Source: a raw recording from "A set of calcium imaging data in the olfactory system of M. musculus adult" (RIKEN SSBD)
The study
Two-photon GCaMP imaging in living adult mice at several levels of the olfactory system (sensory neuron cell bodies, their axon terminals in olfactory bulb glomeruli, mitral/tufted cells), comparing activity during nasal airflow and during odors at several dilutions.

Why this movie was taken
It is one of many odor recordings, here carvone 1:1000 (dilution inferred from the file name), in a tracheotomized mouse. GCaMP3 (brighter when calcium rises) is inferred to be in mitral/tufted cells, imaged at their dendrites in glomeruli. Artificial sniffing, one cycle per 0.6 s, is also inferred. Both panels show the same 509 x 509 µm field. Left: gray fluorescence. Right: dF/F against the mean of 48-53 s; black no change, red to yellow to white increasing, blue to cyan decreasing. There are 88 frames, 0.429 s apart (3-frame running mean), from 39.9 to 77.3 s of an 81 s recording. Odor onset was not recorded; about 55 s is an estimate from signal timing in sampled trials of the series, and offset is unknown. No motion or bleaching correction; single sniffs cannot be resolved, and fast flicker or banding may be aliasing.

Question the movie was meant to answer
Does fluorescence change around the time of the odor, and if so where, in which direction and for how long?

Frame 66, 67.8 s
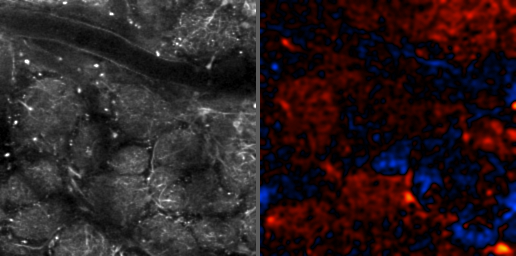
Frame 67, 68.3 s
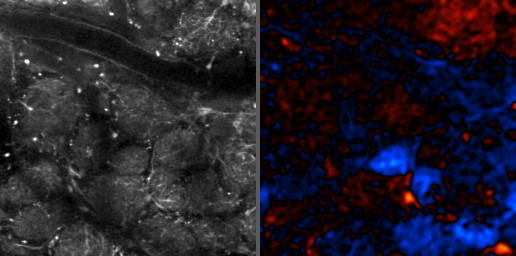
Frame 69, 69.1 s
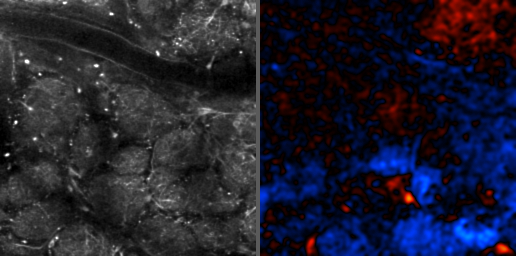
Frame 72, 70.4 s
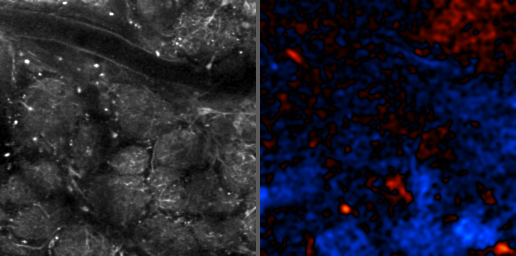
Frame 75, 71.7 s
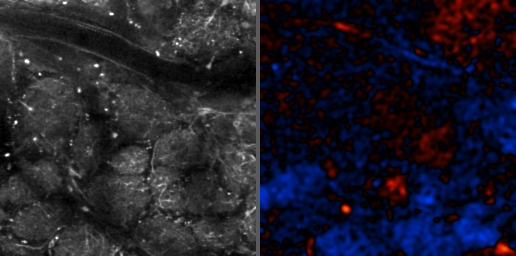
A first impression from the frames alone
Depth of the post-odor undershoot is unrelated to how strongly a glomerulus was excited. Seen: the large glomerulus below the oval is among the most excited yet keeps a positive remnant at 67.8-69.1 s. The less excited oval, touching it, falls 20-25% below rest with a sharp border. The glomerulus right of the lower-edge one undershoots earlier and more deeply than the lower-edge one, although the latter was strongest. A rule of more excitation, more rebound inhibition fails here. Inference: each glomerulus has its own mix of resting airflow drive, sensory adaptation and local inhibition, so the undershoot may report how much tone it had to lose.

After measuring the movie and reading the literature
Post-odor dip follows resting sniff rhythm
When one smell stopped, 8 of 12 measured units in one mouse's olfactory bulb dipped below resting brightness, and the size of the dip followed how strongly each unit already pulsed at the sniff rhythm better than how strongly the smell excited it.

Three tests this claim needs could not be run: sensory-axon imaging of the same glomeruli, a change of airflow at odor offset, and other odors or animals. What follows is one field, one odor and three repeats, with a predictor chosen from the first reader's hint and tested after the fact.

Seen: when carvone stops, excited glomeruli part ways. The oval drops about 20% below rest; the large one touching it, with a higher relative peak and a similar absolute one, returns to baseline and stops. The lower-edge glomerulus was strongest yet dips less than its right neighbour. Eight of 12 glomeruli dip below -5% in all three trials. Drift, neighbouring glow and division by a dim baseline do not explain it.

Two corrections. The neighbour crosses zero first because it starts lower; half-fall times match. And the dip is not unrelated to excitation: peak is weak alone (rho -0.45) but counts once resting rhythm is known (partial -0.70), and a rhythmic glomerulus that was not excited does not dip.

A 0.6 s sniff should alias to 0.66 Hz, and pre-odor traces peak there. That ripple predicts the dip with rho -0.93, holds across trials, and orders 61 of 66 glomerulus pairs against 45 for peak. The advantage over peak is borderline on bootstrap, and the relation fades from -0.95 at the trough to -0.53 later, so duration needs another cause.

Untested is the cause. If airflow drive is lost, the rhythm should shrink during the dip. It did in 26 to 31 of 36 glomerulus-trials, depending on window, but also in two glomeruli that hardly dip and scarcely in the oval. Sensory adaptation, local inhibition, a sensor floor that hides inhibition in quiet glomeruli, or a flow change at the valve could all fit.

Processing: the three-frame mean shrinks the ripple to about 18% by calculation, the same factor everywhere, and blurs timing by about a frame; it cannot make a dip in one glomerulus and not its neighbour. Colour decoding and hand-drawn regions add error, but gray units and a block grid agree. The excerpt ends at 77.3 s, so full recovery is not always seen.

Nearest opened paper: Short and Wachowiak (PMC6597857), who note that seeing suppression with GCaMP depends on baseline activity. What remains is the scaling of the early post-odor dip with resting sniff ripple. The probable source, Iwata et al. 2017, could not be read.

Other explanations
The accounts are not exclusive, so these do not sum to one.
1. Rebound inhibition scaled by excitation, as main cause: about 10%. For: rho -0.45, partial -0.70, 45 of 66 pairs. Against: the large glomerulus, peak 1.1 without a dip. A secondary role is likely.
2. Sensor floor: similar inhibition everywhere, visible only where resting calcium is above the GCaMP3 floor: about 35% as a substantial part. It predicts the same scaling and is not separable here.
3. Adaptation depth during odor: about 5%. Large and wedge adapt alike (66% and 71%) but undershoot +0.01 and -0.16; rho has the wrong sign.
4. Glow, blood volume, drift or denominator artefact: about 3%. Sharp borders, surround subtraction, absolute units, repeats.
5. Shared expression or optical gain: about 5%. Base adds nothing after ripple (partial 0.04), and a gain account does not fit the large glomerulus.
6. A flow change at the odor valve: about 15%; no flow trace, not tested.

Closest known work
PMC6597857 (opened by keyword; Short and Wachowiak 2019) is nearest. Same: artificial inhalation, two-photon GCaMP in mitral/tufted cells, and the statement that detecting inhalation-linked suppression depended on baseline activity. Differs: suppression per inhalation, not after odor offset; no scaling with airflow ripple across glomeruli. Left as new: that scaling, in one field.
PMC8059884 (opened): suppression often with glutamate below baseline, possibly from sensory adaptation, receptor inhibition or reduced tufted-cell drive; measured from odor onset to 0.5 s after offset.
PMC11908152 (opened): across concentrations, excitation in some glomeruli goes with suppression in others; not a post-odor dip within one glomerulus.
PMC7378796 (opened): sniff-locking in sensory and bulb neurons; no undershoot in the passages returned.
PMC3610170 (opened): offset responses tied to sniff bursts in awake mice.
PMC7335155 (opened): antagonism in sensory neurons; no post-odor scaling in the passages returned. PMC4219419 (opened): no match for offset terms.

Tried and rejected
Adaptation depth, response integral and pre-offset level: weak predictors. Resting brightness: rho -0.69 alone, partial 0.04 after ripple. Different fall kinetics of edge and right neighbour: rejected. Dropping any one glomerulus leaves ripple rho at -0.91 to -0.96. Measurements that went the other way: three added regions weaken ripple to -0.86 and raise peak to -0.68; 1.0 Hz also gave rho -0.55 at small amplitude and 0.85 Hz -0.48; over all 294 blocks ripple -0.65 and peak -0.52, a small difference; surround subtraction lowers the ripple rho to -0.83, where base reaches -0.84; ripple reduction is not specific to dipping glomeruli.

